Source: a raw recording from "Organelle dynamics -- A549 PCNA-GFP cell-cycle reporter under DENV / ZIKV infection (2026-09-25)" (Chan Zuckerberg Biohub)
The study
Live A549 human lung adenocarcinoma cells, endogenously tagged with PCNA-GFP (a cell-cycle reporter that marks DNA replication foci in S phase), were left uninfected or infected with dengue or Zika virus at MOI 5 (70,000 cells seeded per well). They were imaged in 3D on the mantis correlative label-free and light-sheet microscope, 33 fields per condition.

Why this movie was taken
It is one field of the Zika well (C4) in a collection made to follow the cell-cycle reporter and cell appearance across the three conditions; it was not chosen for any event and may be uneventful. Left panel: PCNA-GFP fluorescence (white), a projection that may not span the cells' whole depth, reduced in size, gamma 0.55; the brightest parts can saturate. Right panel: label-free phase of the same field, one plane. No channel reports which cells are infected. 91 frames, 30 min apart, 3 h to 48 h after infection; virus was added before filming. 0.227 µm per pixel; no printed clock or scale bar. Bleaching, drift and focus are uncorrected. Fields of one well can overlap.

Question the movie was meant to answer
How, if at all, do the PCNA-GFP signal, cell division and the shape and number of cells change over time in a Zika-exposed well?

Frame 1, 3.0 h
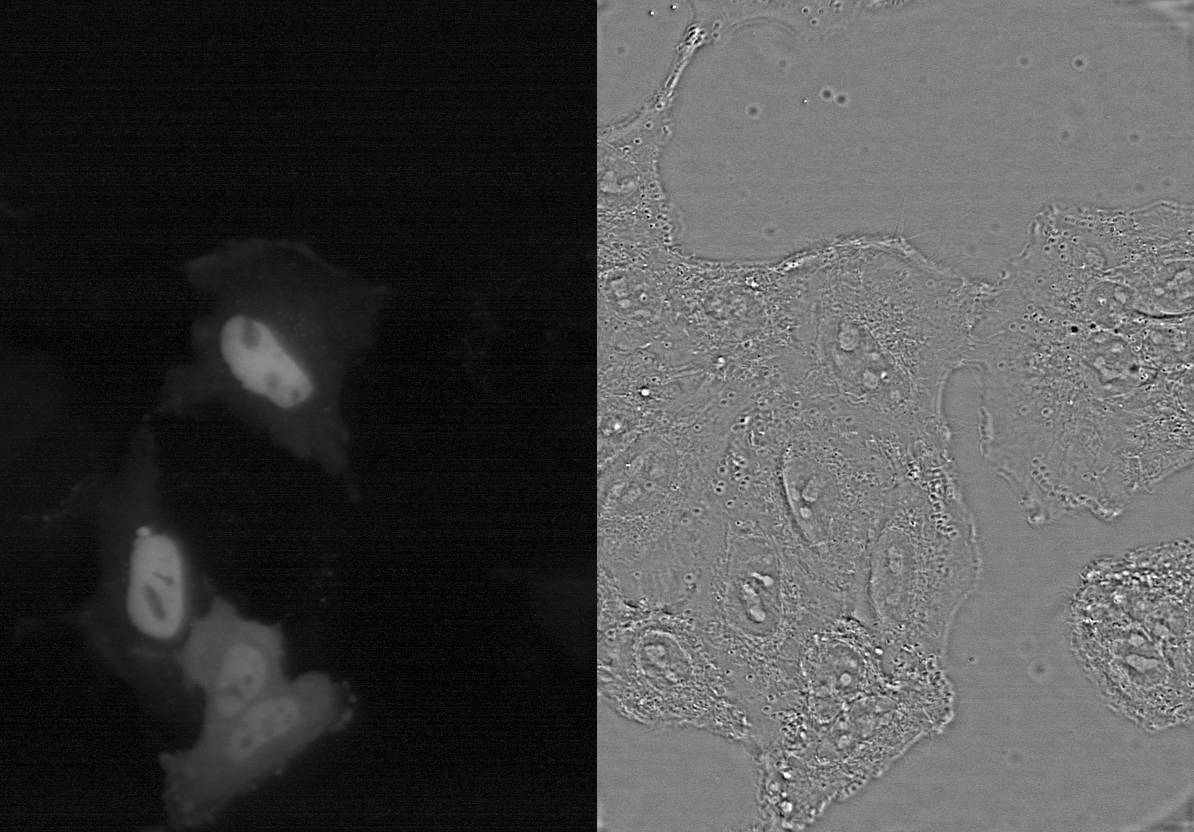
These A549 cells are lung epithelial cells growing as a loose, flat sheet. In each tagged cell PCNA, the sliding clamp that holds DNA polymerase on its template, carries GFP. PCNA is spread through the nucleoplasm in G1 and G2, gathers into replication foci in S phase, and disperses through the cell when the nuclear envelope breaks down at mitosis. Zika virus, by contrast, copies its RNA on ER membranes in the cytoplasm, so any effect on the cell cycle would be indirect. At 3 h, work in other cells suggests that virus is only entering and beginning translation.

The sheet looks healthy: the cells are well spread, with clear nuclei and prominent nucleoli, thin margins facing open substrate, and no rounded mitotic or dying cells. Only four cells show clear PCNA-GFP, so most of the population is untagged or too dim to follow. Two hold bright, even nuclear PCNA that is excluded from the nucleoli; without visible foci they are probably in G1 or G2, though fine early-S foci could blur out in this projection. The two adjoining cells below have dimmer nuclei and relatively more cytoplasmic PCNA. They may be sisters in early G1, but their division was not filmed. Nothing here identifies infected cells.

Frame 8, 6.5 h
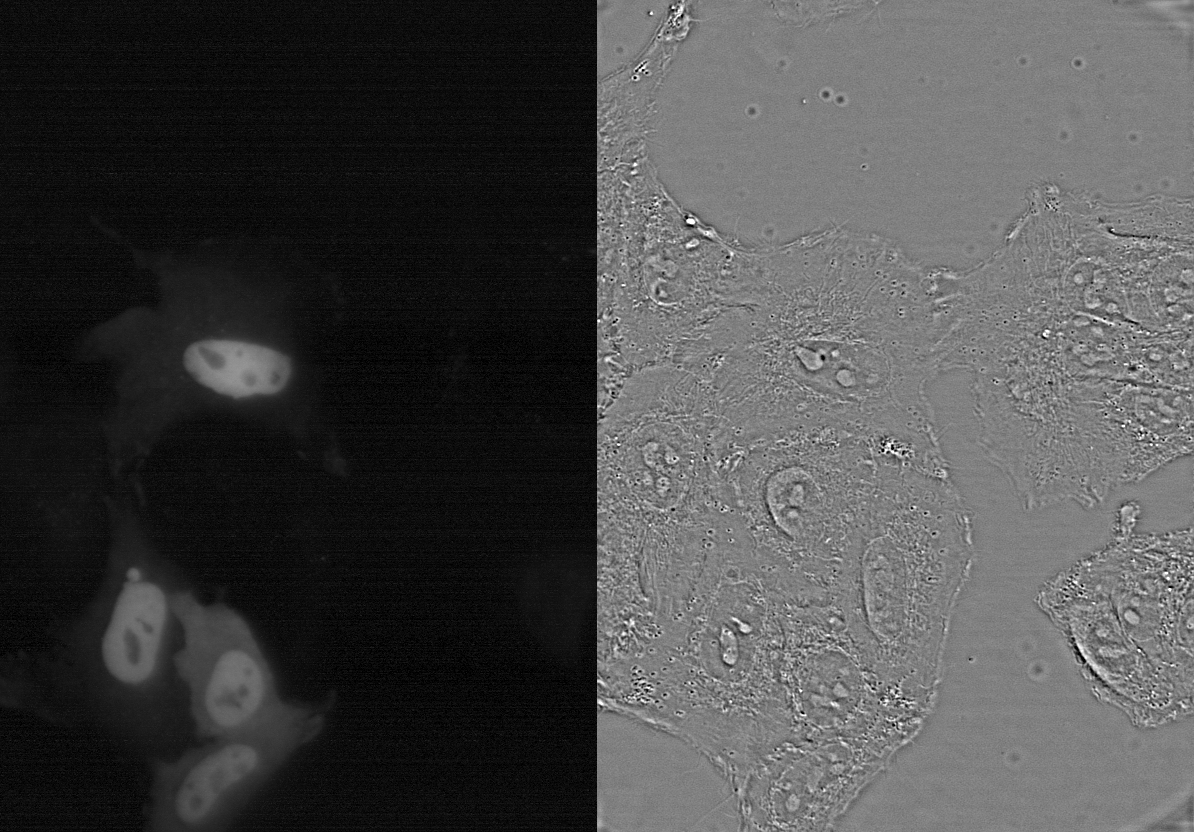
The two dim PCNA-GFP cells are shifting toward a more nuclear PCNA distribution while they crawl apart. Their nuclei now stand out more clearly from the cytoplasm, and the upper nucleus looks somewhat larger. This fits sister cells moving through G1, importing and accumulating PCNA before replication, and modestly supports the earlier guess. However, cytoplasm thinning as the cells spread would also lower its projected signal. Neither nucleus shows replication foci.

The two brighter cells keep even nuclear PCNA, so no S-phase entry or exit is evident. The upper nucleus turns by several tens of degrees as its cell reshapes, probably under cytoskeletal forces. Beside the other, a small PCNA-positive body persists and becomes more distinct; it is probably a micronucleus or nuclear bleb, and since it was present at 3 h, it gives no evidence of a Zika effect.

The cells remain spread and motile, broadening contact across the gap to the neighbouring group. In that group an untagged cell draws in onto retraction fibres at 4.5 to 5 h and is flat again, with visible nucleoli, by 6 h. This is fast enough for a mitosis, but the cell is cut by the field edge and no daughters can be resolved, so a reversible contraction is equally possible. No death is visible.

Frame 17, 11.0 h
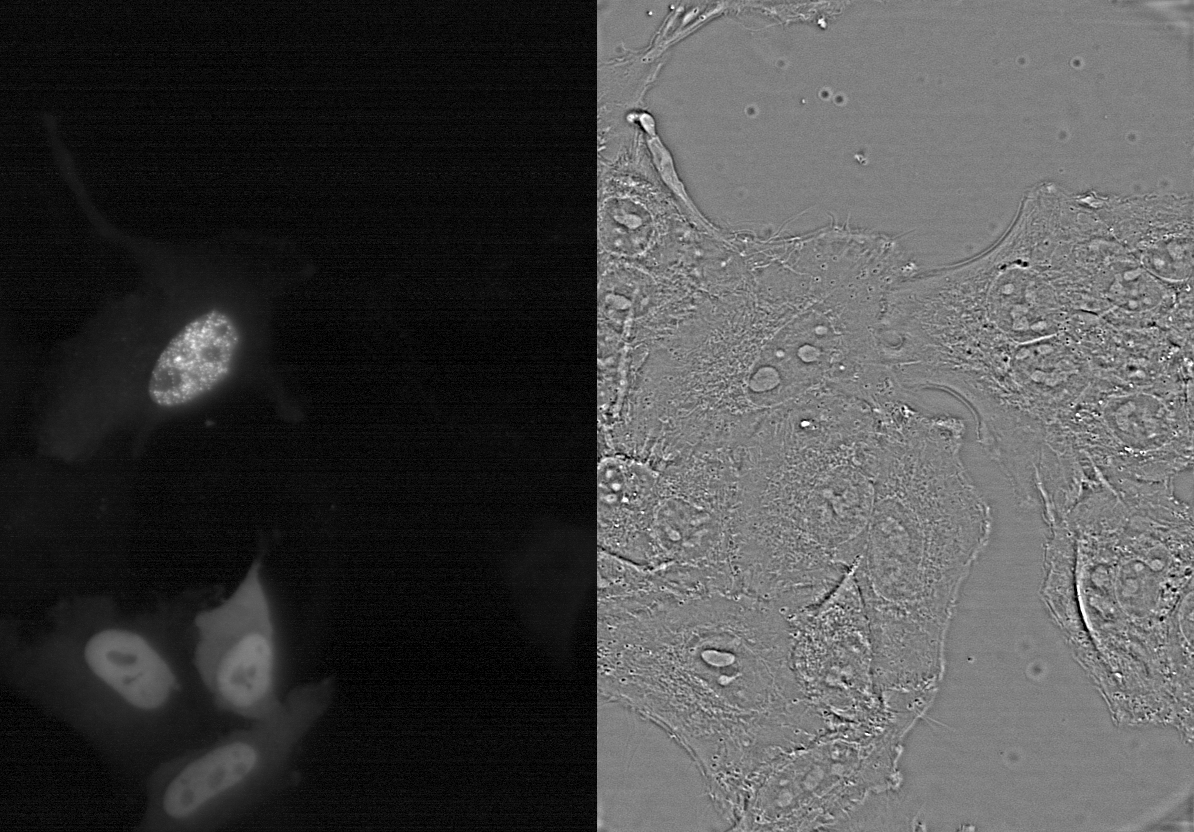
The upper bright PCNA-GFP cell has entered S phase. Its nuclear PCNA is even through 10.5 h, but by 11 h it has gathered into many foci across the nucleoplasm, sparing the nucleoli. Clamps are probably being loaded at newly fired origin clusters, and the widespread pattern fits early S. This makes the preceding even state most likely G1, resolving the earlier G1-or-G2 question. Replication has therefore begun in the Zika well, though this cell may not be infected.

Cells are also dividing. In the right-hand group an untagged cell is fully round at 7.5 h, and by 8.5 to 9 h it has been replaced by two adjoining nuclei with re-formed nucleoli. A faintly tagged cell at the sheet's left edge rounds by 9 h, cleaves into two blebbing daughters by 9.5 h, and these flatten with separate nuclei by 11 h. A third cell, beside the first pair, rounds at 10 h and is flat by 10.5 h, but the field edge hides its outcome.

The lower cells show no foci. One of the presumed sisters contracts into a tapered shape and keeps strong cytoplasmic PCNA, weakening my earlier claim of progressive nuclear import; cell thickness probably contributes. The other bright nucleus rotates with its small PCNA-positive body, which becomes hard to separate from the nuclear edge.

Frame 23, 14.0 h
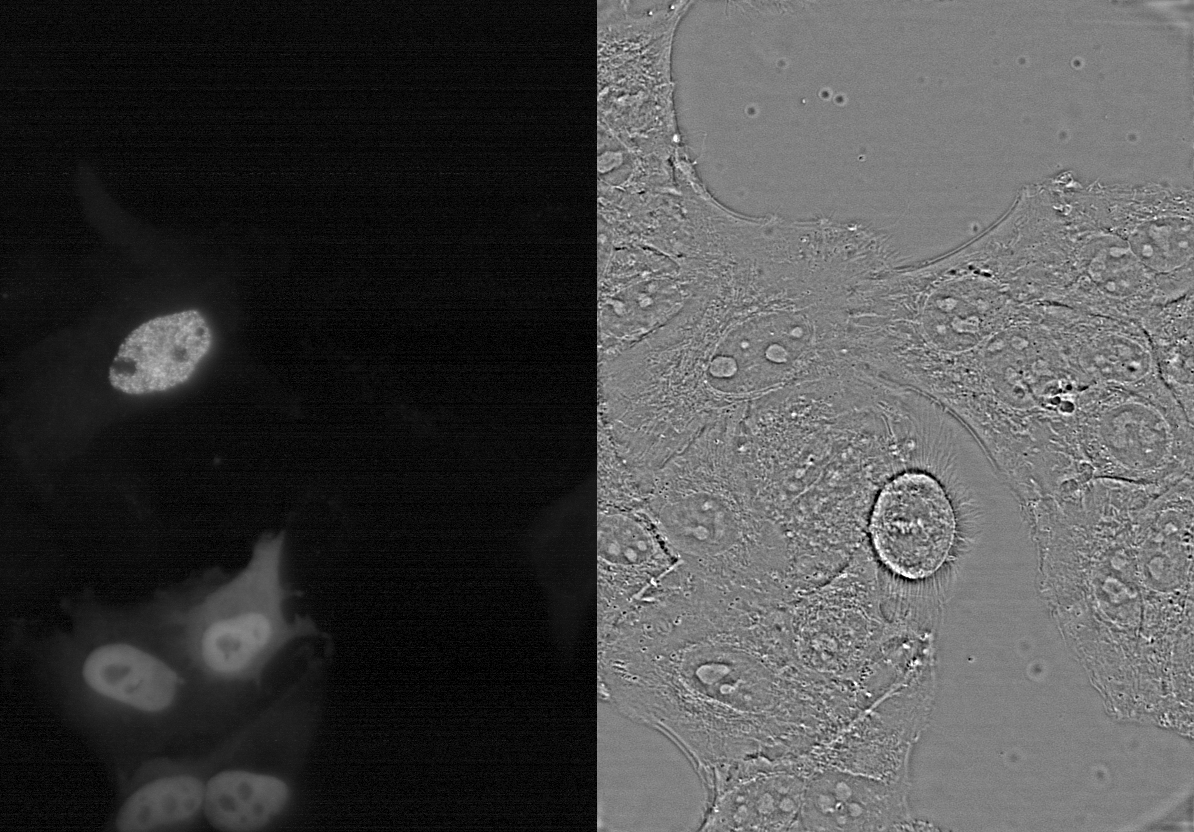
Cell division continues in the sheet. An untagged central cell rounds up at 12 h, still anchored by retraction fibres, and by 13 h has respread as two granular halves separated by a new boundary, so it probably divided. Its neighbour at the gap is still flat at 13.5 h and by 14 h has rounded, with radiating retraction fibres and a central band that fits chromosomes aligned at metaphase. Mitotic entry is therefore not generally blocked, though neither cell is known to be infected.

The upper tagged cell remains in S phase. Its PCNA foci become finer and more uniformly packed, probably as more origins fire, with no late-S coarse clusters yet.

The tapered cell pushes broad fingers toward the space vacated at 12 h, then withdraws them, leaving beaded remnants, as that neighbour respreads. This suggests that neighbours limit its spreading.

A second tagged nucleus appears from 13 h beside the lowest one. No mitosis precedes it, so it probably moved into view, either in a neighbouring cell or as part of a binucleate one.

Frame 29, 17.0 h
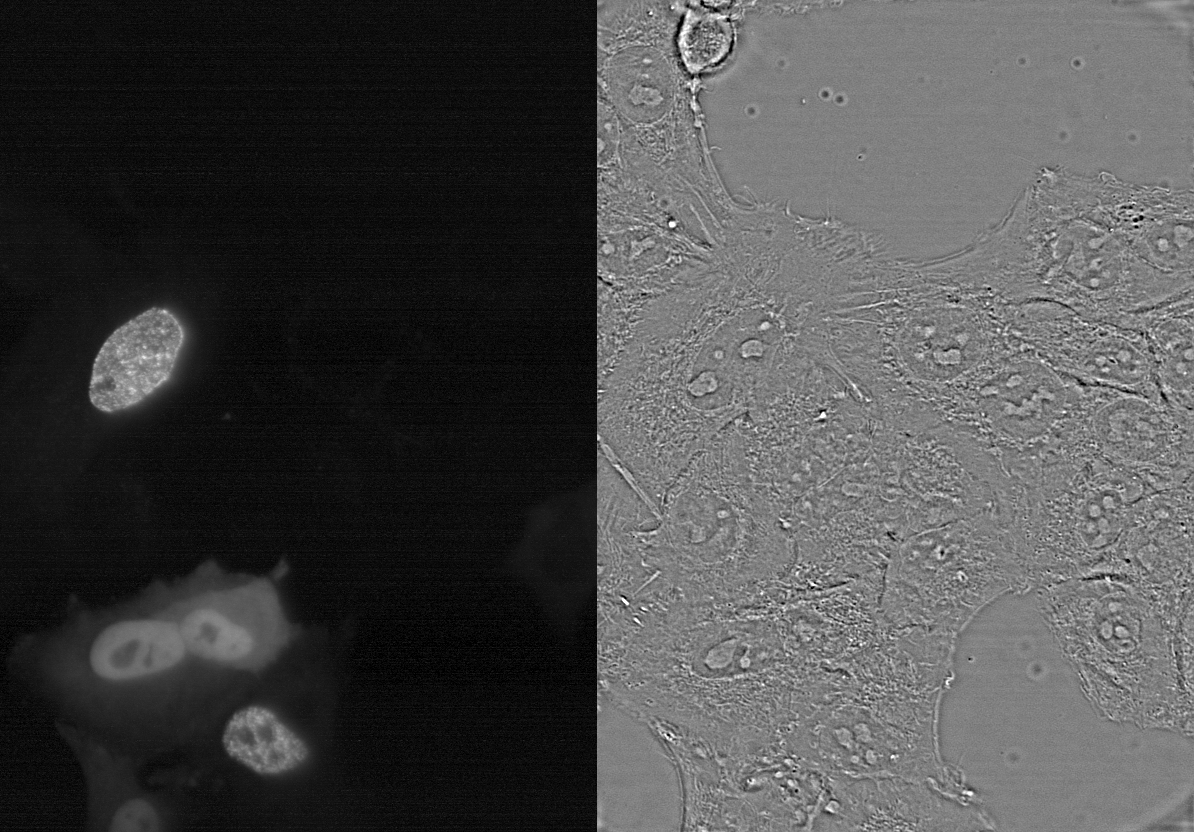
A second tagged cell has entered S phase. The right-hand nucleus of the lowest pair holds even PCNA through 15.5 h, forms foci by 16 h and is densely studded by 17 h, probably as origins fire. Its former neighbour moves away and stays even, which argues against my binucleate suggestion, since nuclei sharing cytoplasm usually replicate together. The upper cell, about 6 h into S, now has brighter foci and PCNA lining its nuclear edge, consistent with a move toward mid-S and replication of peripheral chromatin.

The metaphase cell at the gap has divided: by 14.5 to 15 h it lies flat as two granular daughters with a fresh boundary between them. The spreading sheet then bridges part of the gap. Across it, another untagged cell divides: its nucleoli fade by 15 h, two chromatin masses lie either side of a cleft at 15.5 h, and two flat daughters with re-formed nucleoli and a boundary between them are clear by 16.5 h. A cell at the upper margin is round from 15.5 to 16.5 h, and at 17 h has become two adjoining bodies, one tapered and one mostly out of view, probably also a division.

Replication and mitosis continue in this well, with no clear cell death.

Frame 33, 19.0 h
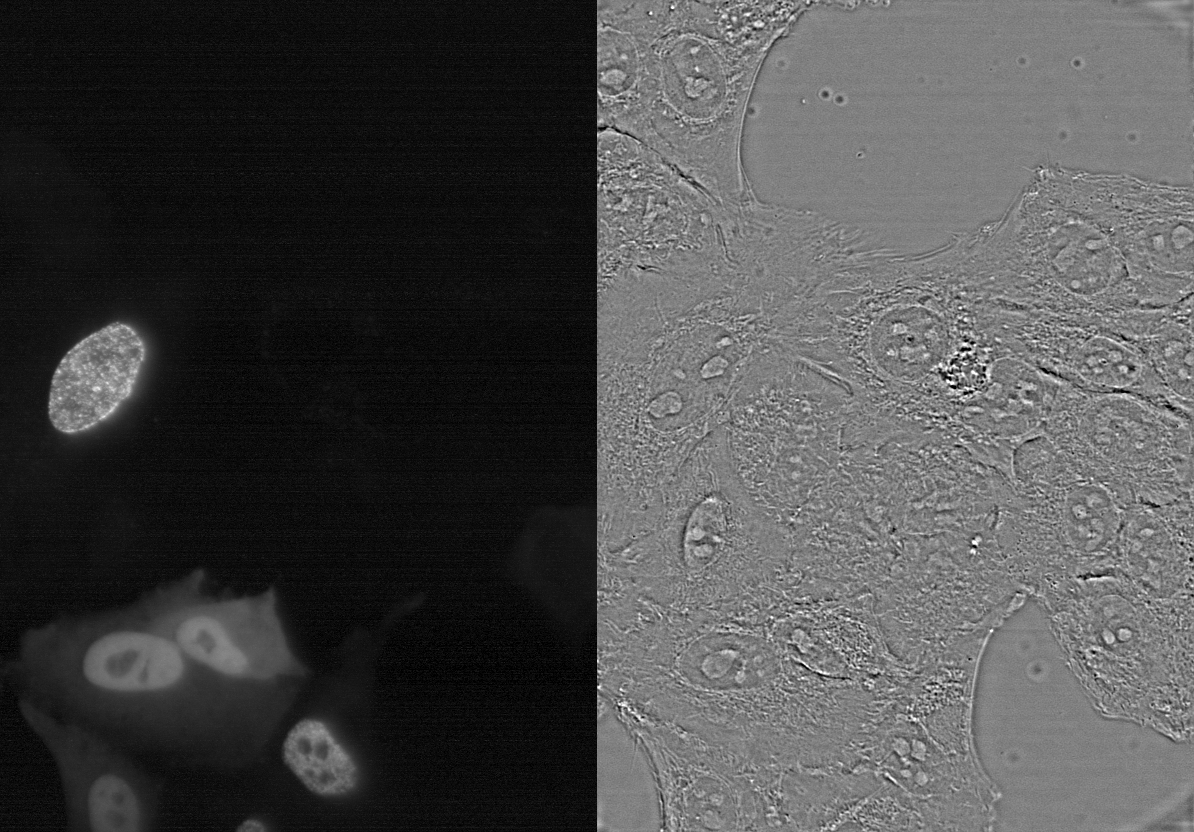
The two tagged S-phase cells keep replicating, about 8 h and 3 h after their foci appeared. In the upper nucleus, PCNA now forms more distinct foci with darker chromatin between them and a sharper peripheral rim, strengthening the mid-S reading. The lower nucleus stays finely studded around its nucleoli as its cell moves toward the gap. The presumed sisters still show even PCNA, so they have not visibly begun S phase.

The body left at the upper margin has flattened by 17.5 h and its border spreads outward, as expected of a daughter re-adhering after division.

From 17.5 h, dark granules gather into a compact cluster between two adjacent untagged nuclei that may share one cytoplasm. These are probably vesicles or lipid droplets carried inward along microtubules toward a shared centrosomal region. Zika remodels perinuclear membranes in other cells, but granules also occur elsewhere here and do not identify infection. Left of centre, a flat nucleus narrows by 18.5 h and keeps its nucleoli, probably through mechanical squeezing, although early contraction before mitosis or death remains possible.

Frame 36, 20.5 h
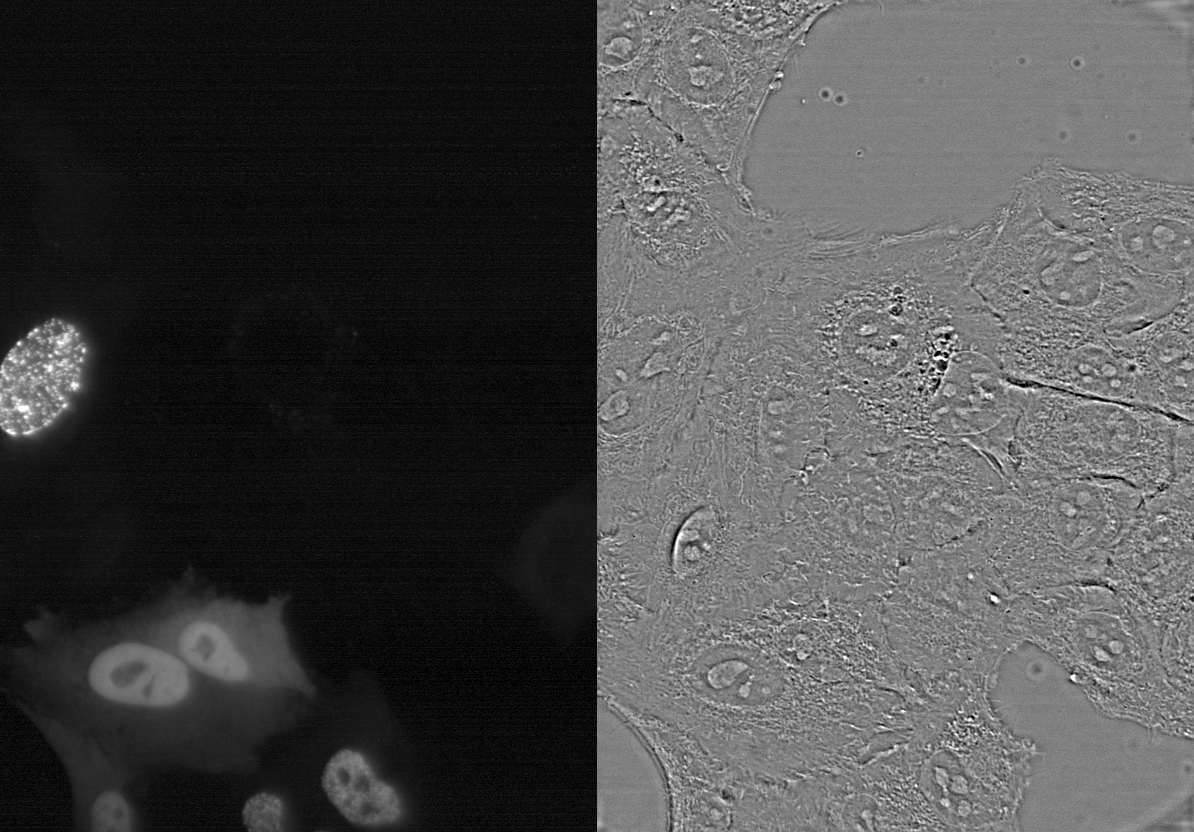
The upper tagged cell is advancing through S phase, probably from mid toward late S. About 9.5 h after its foci appeared, its PCNA has gathered into fewer, brighter and more separate clusters, including coarse patches at the nuclear edge. Clamps are probably concentrating on later-replicating heterochromatin. The cell is sliding out of view, so its S-phase exit may be missed.

The lower replicating nucleus keeps its fine foci as its cell moves toward the gap. A third nucleus with punctate PCNA enters from the field edge, already in S phase, while the presumed sisters stay even.

The untagged cell's granule cluster loosens into an arc, with others around the nucleus, so the gathering is not progressive. Faint fluorescent puncta there may be autofluorescence, perhaps from lysosomes.

The narrowed nucleus remains compact with visible nucleoli and a dark crescent at one side, which weakens the mitotic-entry reading. Neighbours spread into the gap's apex. No mitosis or death is evident.

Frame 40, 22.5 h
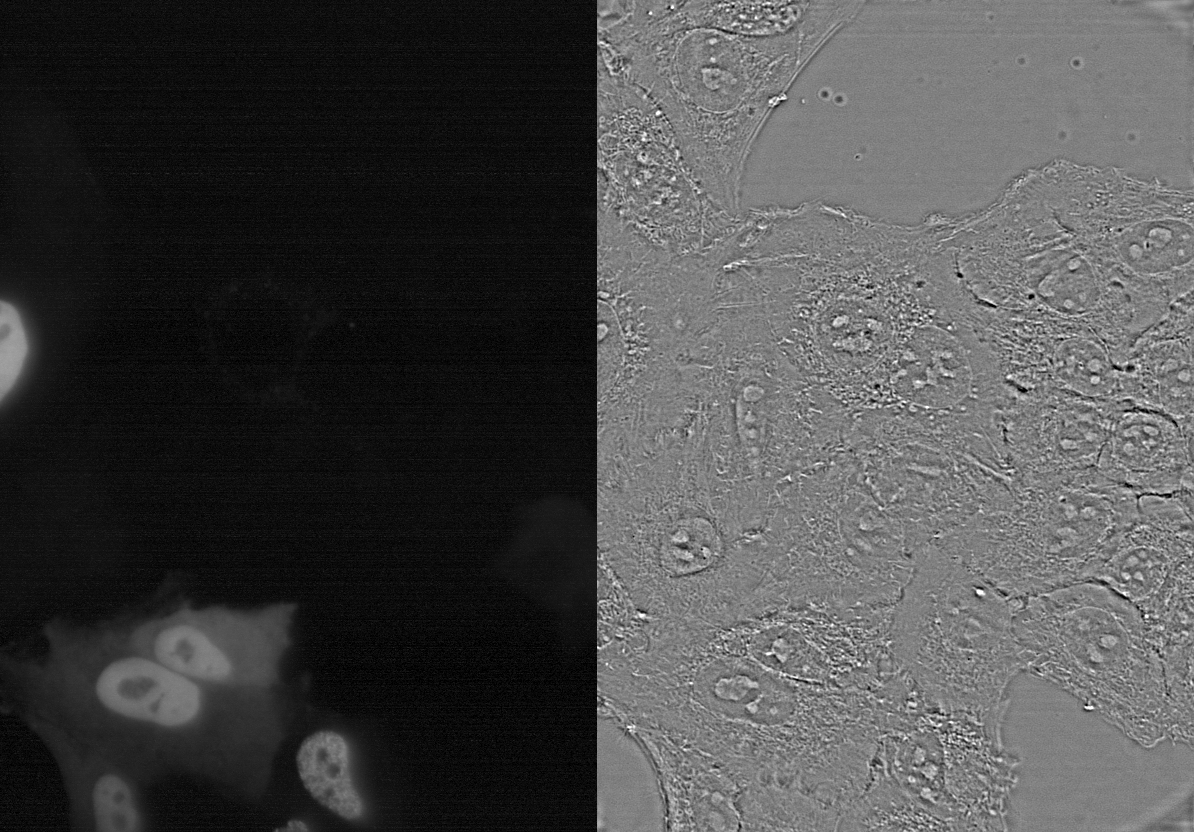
The upper tagged cell has completed S phase, just before sliding mostly out of view. Its coarse late-S foci are still dense at 21 h, reduced to scattered points at 21.5 h and gone by 22 h, leaving even nuclear PCNA that spares the nucleoli. Clamps are probably being unloaded as the last late-replicating domains finish, placing the cell in G2. From first visible foci, S phase lasted about 11 h, with no sign of arrest, although this cell's infection status is unknown.

An untagged cell in the right-hand group clearly divides: it contracts by 21 h, forms two rounded daughters by 21.5 h, and these flatten with visible nucleoli by 22.5 h. A faintly tagged neighbour rounds at 21.5 h and flattens by 22 h, probably also dividing, though I cannot pair its daughters.

The narrowed nucleus becomes rounder and loses its dark crescent, favouring reversible squeezing over death. The dark granules disperse, so their clustering was transient. The lower S-phase nucleus remains punctate, and the presumed sisters stay even.

